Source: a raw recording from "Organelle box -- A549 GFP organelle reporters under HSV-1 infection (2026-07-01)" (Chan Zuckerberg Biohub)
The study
Live human A549 lung adenocarcinoma cells, each well carrying one GFP-tagged organelle marker, are left uninfected or given mCherry-tagged herpes simplex virus 1 (HSV-1) at MOI 3 and imaged on a spinning-disk confocal.

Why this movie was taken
It is one of 16 fields from infected well B4; 9 uninfected fields come from well A4. The collection surveys organelle markers with and without infection; this field was not chosen for what it shows. Top left: GFP-tagged ACTB (actin cytoskeleton), maximum projection that may not span the whole cell depth. Top right: label-free phase reconstructed from brightfield, one plane. Bottom left: viral mCherry, which fills infected cells, one plane. Bottom right: Hoechst (DNA), one plane. Seven frames, at 0, 3, 6, 9, 12, 15 and 18 h after virus was added; 0.351 µm per pixel. Cells can move, divide or detach unseen between frames. Fluorescence is shown at fixed contrast with gamma 0.7, and the brightest parts can saturate. Bleaching, drift and focus are uncorrected. Fields of one well may overlap and are not independent replicates.

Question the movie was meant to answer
Over 18 h after virus is added, what happens, if anything, to the actin reporter, cell shape, viral mCherry and DNA stain, and when?

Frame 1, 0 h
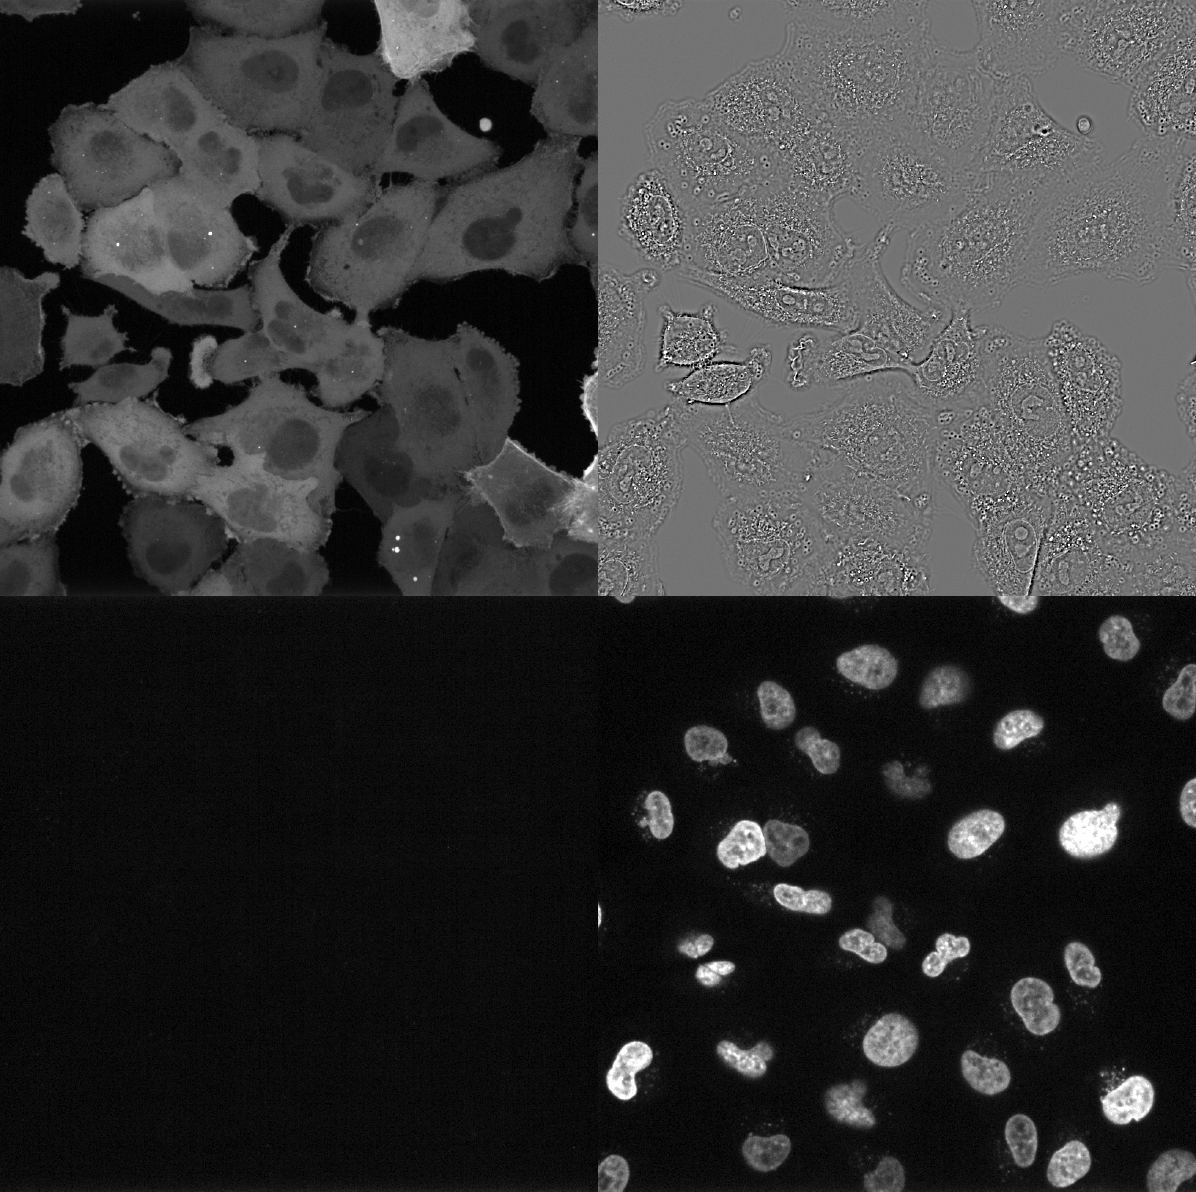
These A549 lung epithelial cells are still adherent and well spread, and no viral gene expression can be detected: mCherry is at background throughout the field, as expected before incoming HSV-1 genomes have reached nuclei and been transcribed.

Actin cycles between soluble monomer and filaments, which support the cell cortex, drive protrusion and anchor the cells to their substrate and neighbours. Most GFP-ACTB here forms an even cytoplasmic haze, probably largely unpolymerised actin, that leaves the nuclei darker. Filament-rich structures show as brighter, finely spiked free margins, probably small ruffles, filopodia or retraction fibres, and few thick stress fibres are visible. Reporter level differs several-fold between neighbours, so each cell is best compared with itself.

Phase shows broad, thin, granular cells in loose islands, with a few narrower, more compact ones. Hoechst shows interphase nuclei with textured chromatin; many are already lobed or indented, so irregular nuclear shape alone cannot later be blamed on virus.

In other work, HSV-1 replicates its DNA in nuclear compartments that displace host chromatin, and infected cells often lose adhesion and round up. At MOI 3, about 95% of cells would receive virus if infection were random, so the experiment tests when viral expression begins and whether actin, shape and chromatin change with it.

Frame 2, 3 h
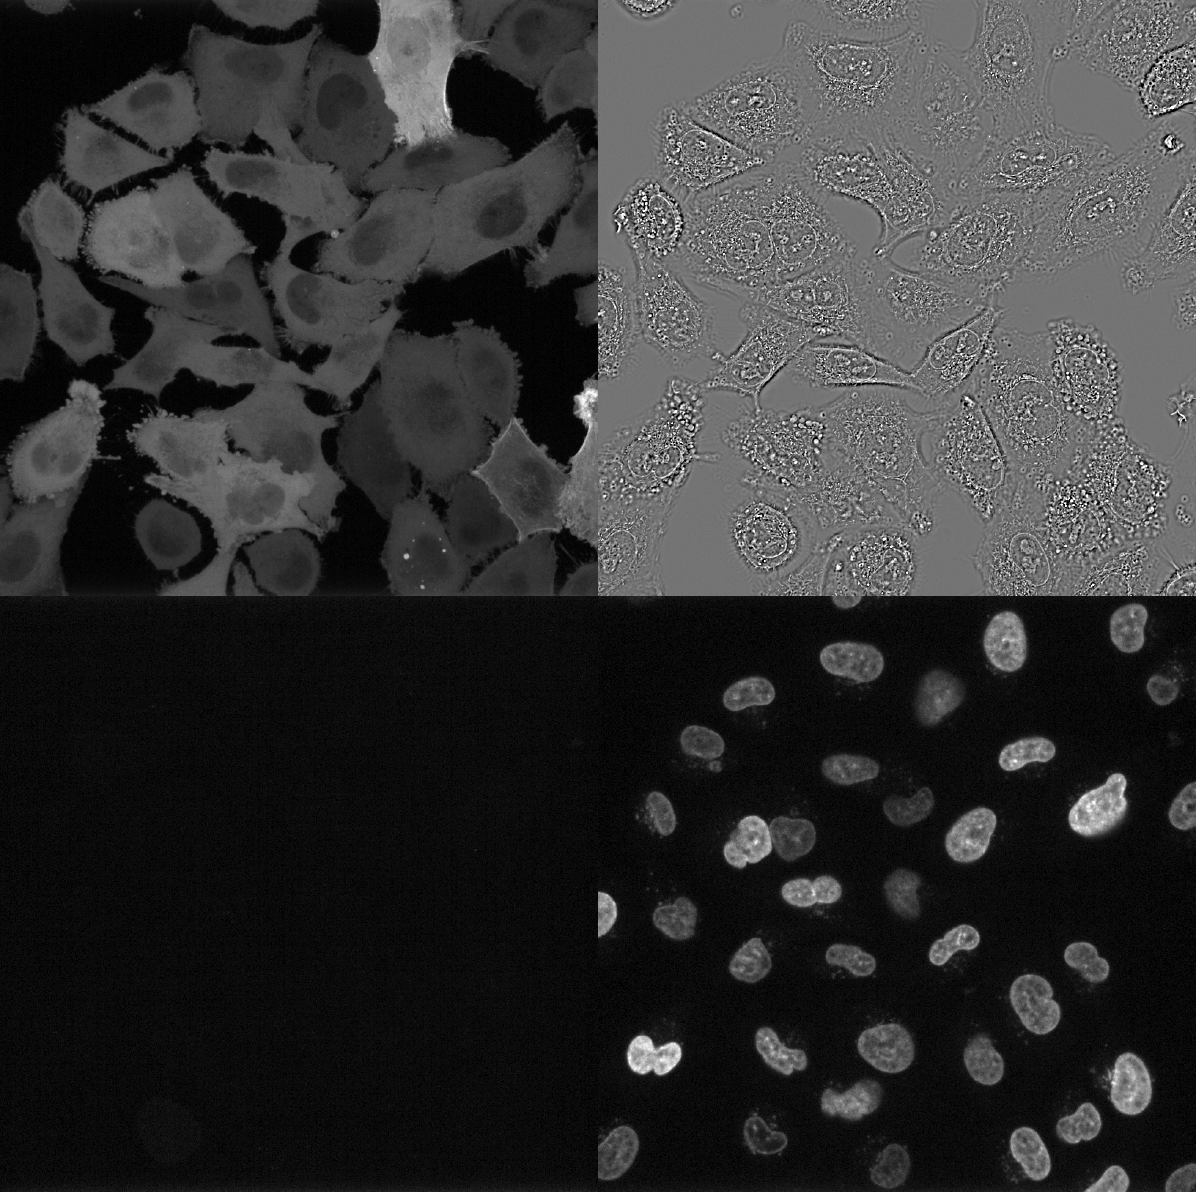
Viral gene expression has probably begun in one cell. The isolated cell near the lower-left edge carries faint mCherry, just above background, and it has drawn in its spread margins to become rounder and smoother. Its Hoechst has gone from textured throughout to a thin rim around a dim interior, which would fit early chromatin displacement by viral replication compartments; focus could contribute. Its lower-right neighbour also rounds but has no detectable mCherry, so rounding alone does not identify infection.

Elsewhere, cells remodel their edges. Several islands open gaps bordered by actin-rich spikes, probably retraction fibres, and a lower-left cell forms a knobbly, actin-bright end. Without visible mCherry, these changes could reflect ordinary motility or infection still below detection.

The two compact left-hand cells have spread, and their small bright nuclei are now broader and dimmer. They are perhaps daughters of a recent division flattening out. Many other nuclei are modestly dimmer too, which bleaching or focus could explain.

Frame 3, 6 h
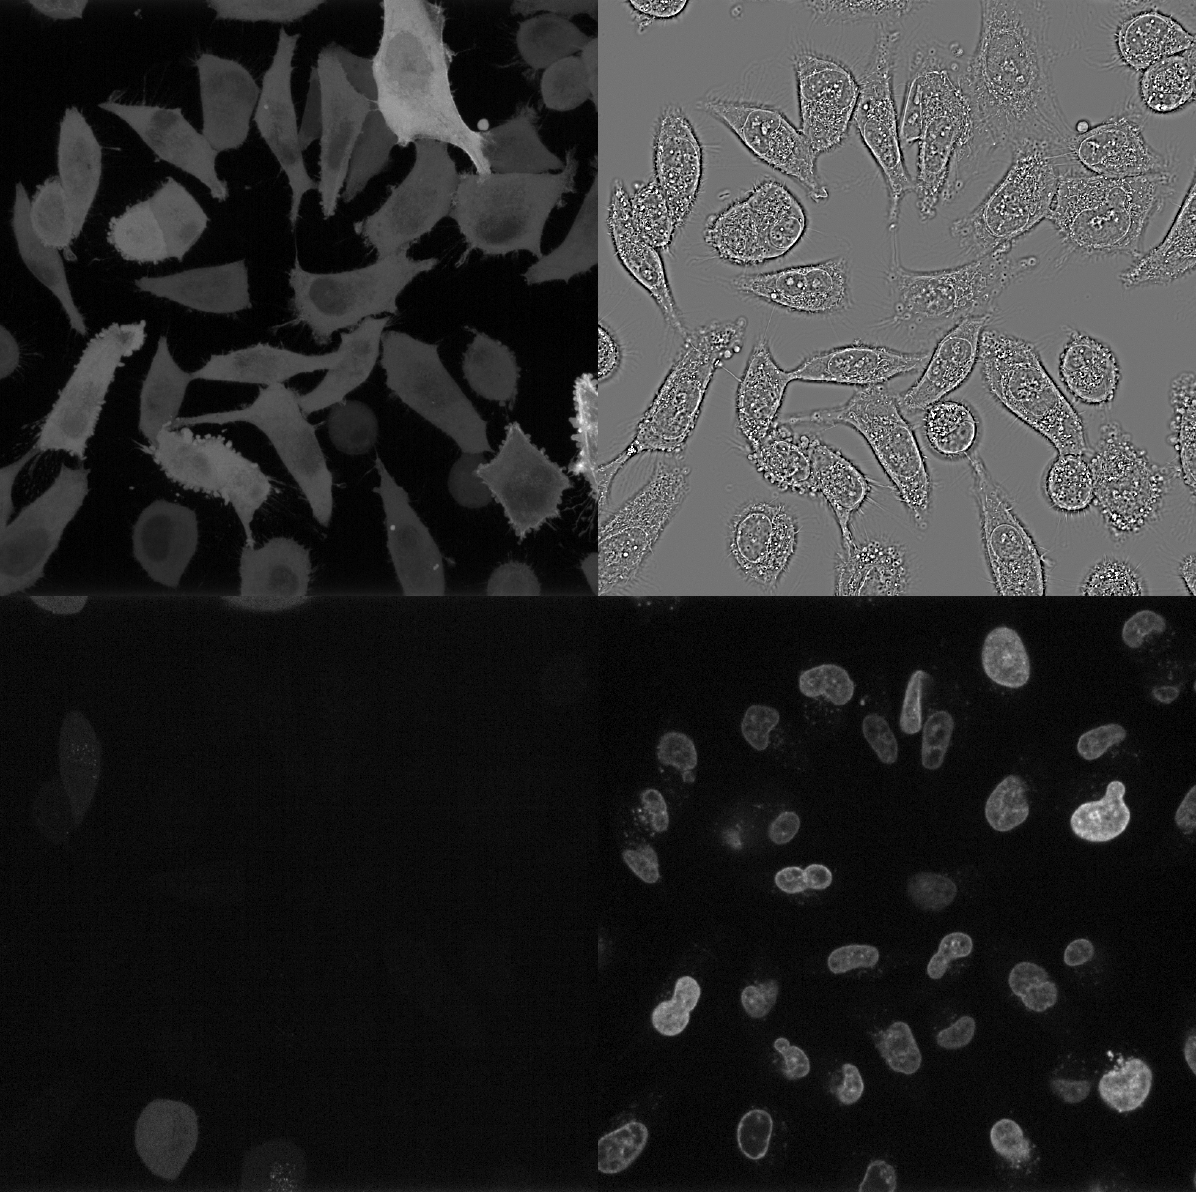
Cells across the field are now pulling in and letting go of one another, well ahead of most detectable viral expression. The area they cover falls from about 73% to 49% of the field in three hours. The islands break into separate spindle-shaped or tapered cells trailing thin actin-containing retraction fibres, and a few carry knobbly, bleb-like margins. Two weakly labelled cells have become smooth spheres, but their nuclei lack condensed chromosomes, so lost adhesion fits better than mitosis. Within the cells that retract, GFP-ACTB stays about as bright as before, so it is mainly redistributed with cell shape.

The first infected cell's mCherry has risen, and its nucleus is now a sharp Hoechst rim around a dark interior, strengthening the case for chromatin displacement by replication compartments. Its lower-right neighbour, which rounded without mCherry at 3 h, now expresses it faintly, as do two touching cells at the left and two at the top edge.

Shape change therefore preceded visible mCherry in that neighbour. Many retracted cells may likewise be infected below detection. Uninfected fields imaged the same way do the opposite over these hours, spreading to cover more of the substrate, so generic imaging or culture stress is an unlikely cause; adding the virus stock probably is, through entry, early viral genes or something else in the inoculum.

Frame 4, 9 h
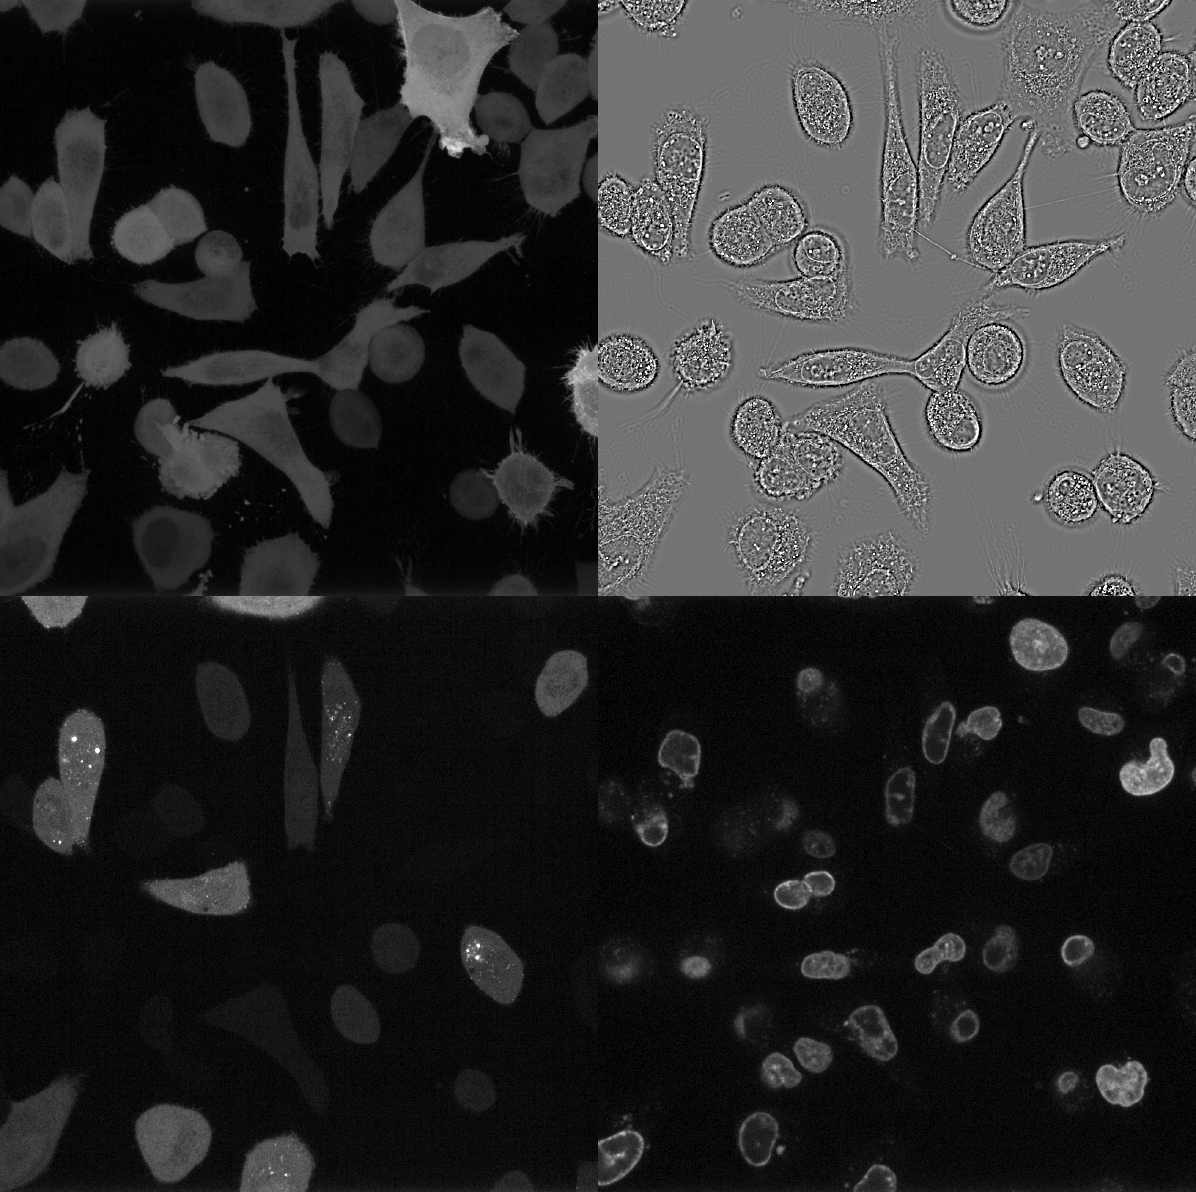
Viral gene expression now becomes widespread. Well over a dozen cells carry mCherry, up from about half a dozen, and the early expressers at the left and lower edges have brightened. Several contain bright mCherry puncta, perhaps reporter gathered in vesicles or aggregates.

Chromatin changes follow the same cells: the spindle-shaped, left-hand and right-hand expressers show Hoechst rims or dim nuclear interiors, consistent with replication compartments spreading into the space chromatin held.

Rounding also spreads, and cells leave actin-containing fibres and fragments on the substrate. Yet it tracks mCherry poorly. Some bright expressers stay elongated, while a spiky rounded cell at the left and another at the lower right lack detectable mCherry; the latter keeps a bright, textured nucleus. The brightest GFP-ACTB cell, at the top, likewise stays spread and mCherry-negative. Expressing cells mostly have smooth margins and even GFP-ACTB, suggesting loss of edge protrusions rather than loss of actin.

Later expression in some retracted cells supports hidden infection at 6 h, but not for every cell.

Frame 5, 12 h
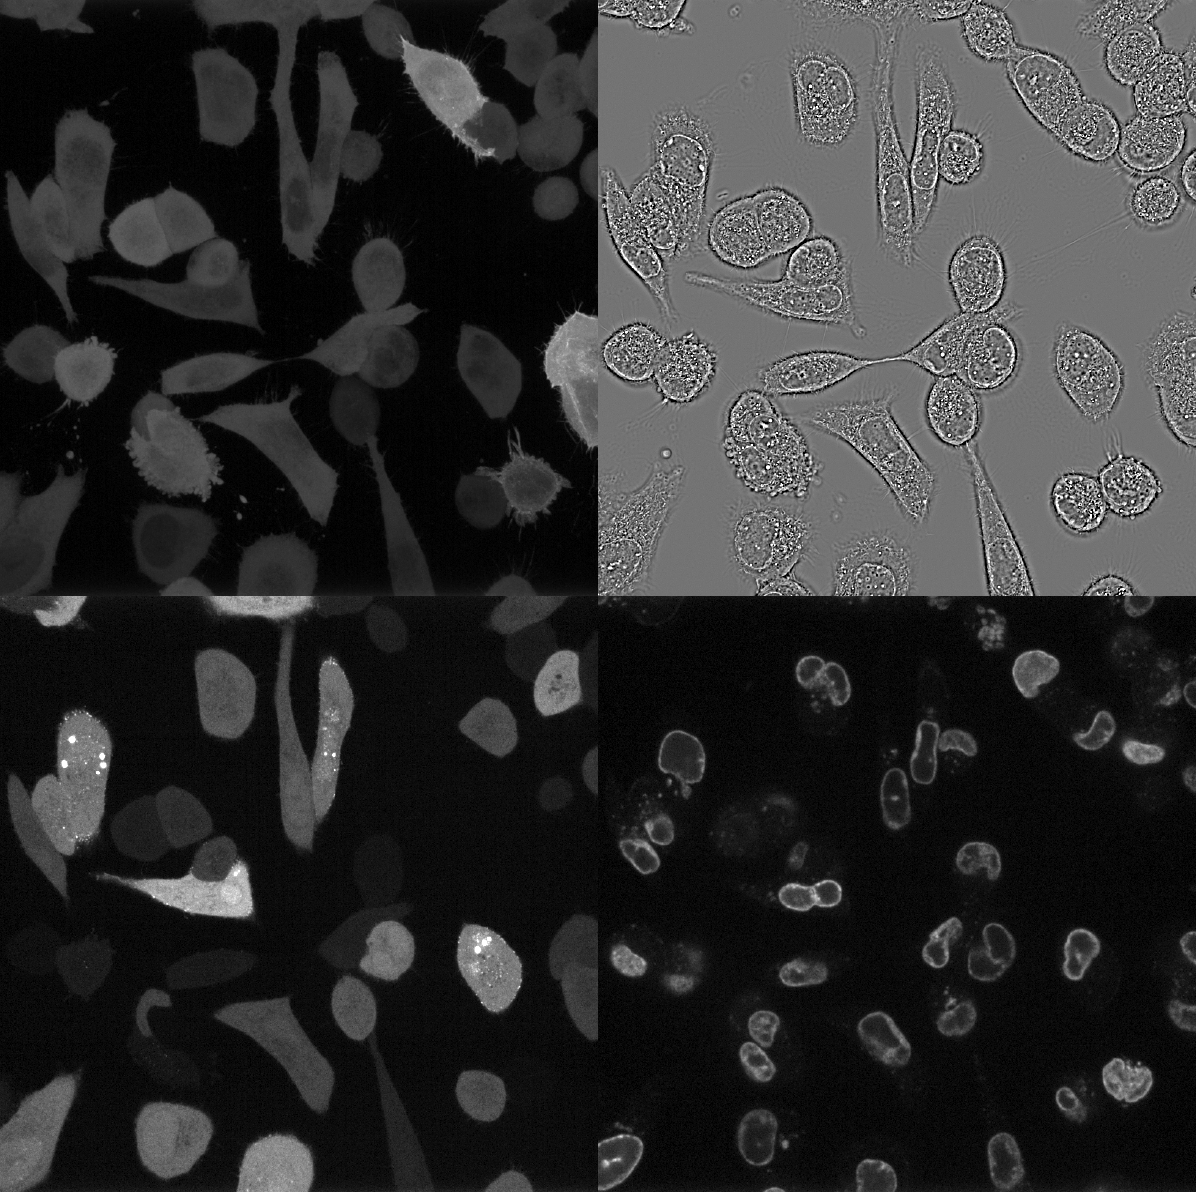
Viral expression now reaches most cells and deepens in the early expressers. The wedge-shaped cell left of centre brightens most, and its nucleus stands out above the cytoplasm, so some mCherry is nuclear. Puncta in the left- and right-hand expressers are larger or brighter, perhaps through vesicle fusion or growing aggregates.

Hoechst rims now predominate, consistent with replication compartments displacing chromatin in more cells. The spiky rounded cell at the left turns faintly mCherry-positive, so it too rounded before detectable expression. The lower-right spiky cell is at most barely above background, with textured chromatin.

The brightest GFP-ACTB cell retracts from a broad polygon to a compact spindle, still without detectable mCherry; infection too early to detect or ordinary contraction could explain this. Two central cells pull apart, leaving a thin tether.

Rounding is not a one-way endpoint: the oval upper-left expresser becomes broader and more angular, and several positive cells stay elongated. GFP-ACTB persists throughout, favouring altered adhesion and cortical remodelling over wholesale actin loss.

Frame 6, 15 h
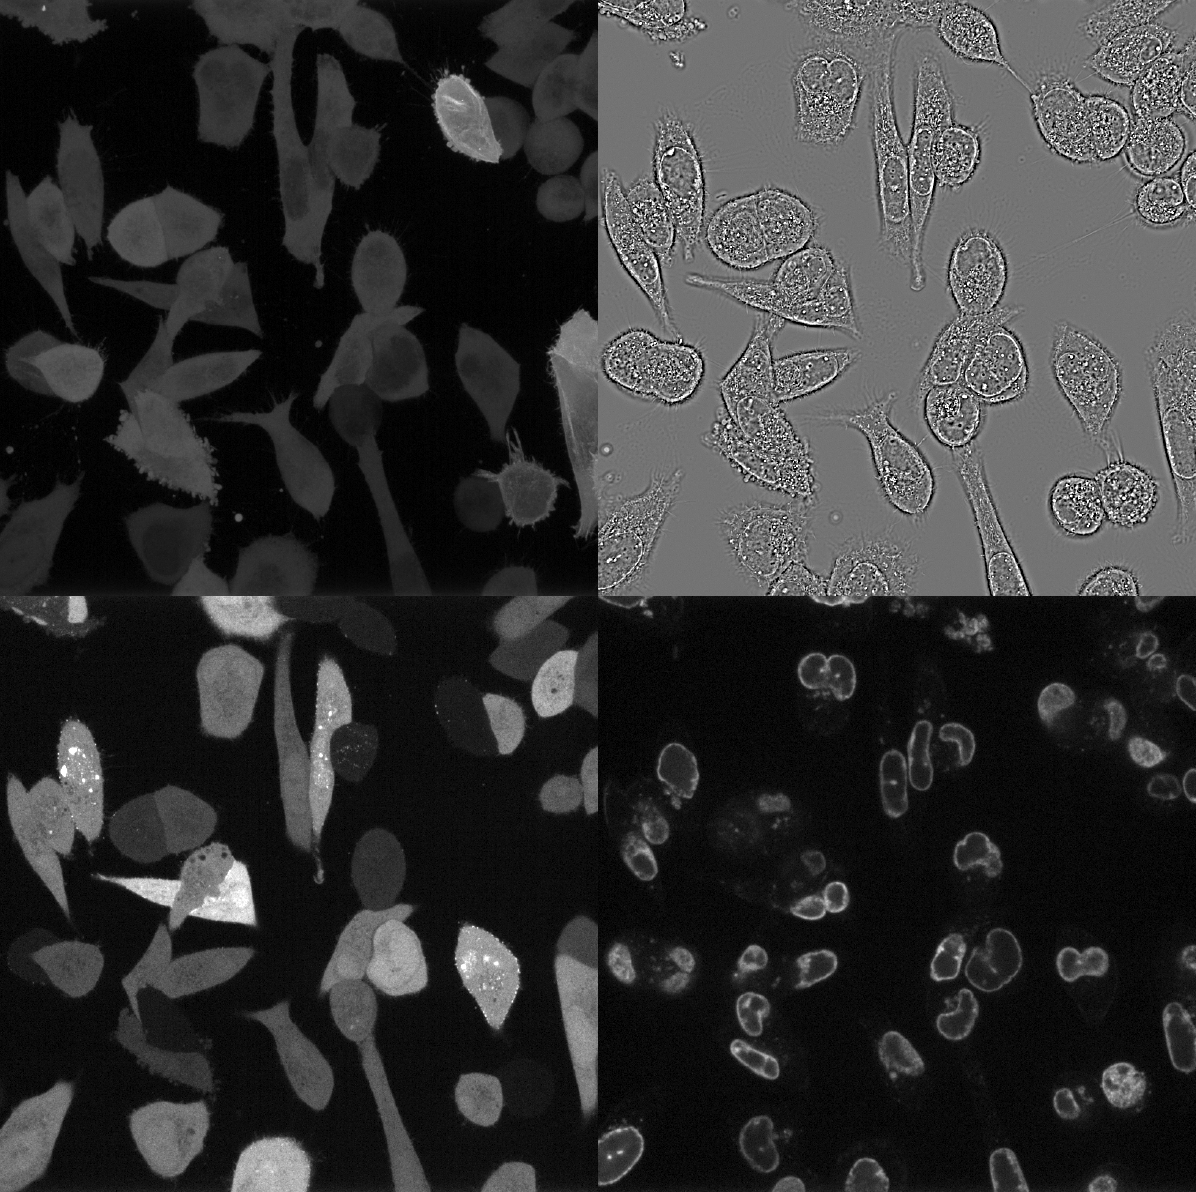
Infection is now close to field-wide: late expressers are catching up while early ones continue to fill with mCherry. The brightest GFP-ACTB cell, which retracted before detectable expression, turns faintly mCherry-positive as it compacts into an oval with bright actin streaks. This favours hidden early infection over unrelated contraction. The lower-right spiky cell now also rises faintly but clearly above background while its chromatin remains mostly textured, whereas most expressers keep Hoechst rims.

Cells are still motile and can respread. The round cell against the wedge-shaped expresser flattens into an irregular form with dark, vacuole-like holes, and the left spiky cell loses its spikes as mCherry rises. The polygonal cell below centre narrows, and the central tether has gone. Actin thus probably still supports contraction and spreading, without wholesale loss of GFP-ACTB.

In the left-hand expresser with bright puncta, a few large ones remain among many smaller ones, weakening my 12 h suggestion of steady fusion or aggregate growth; in the right-hand expresser many lie along the margin, perhaps in vesicles.

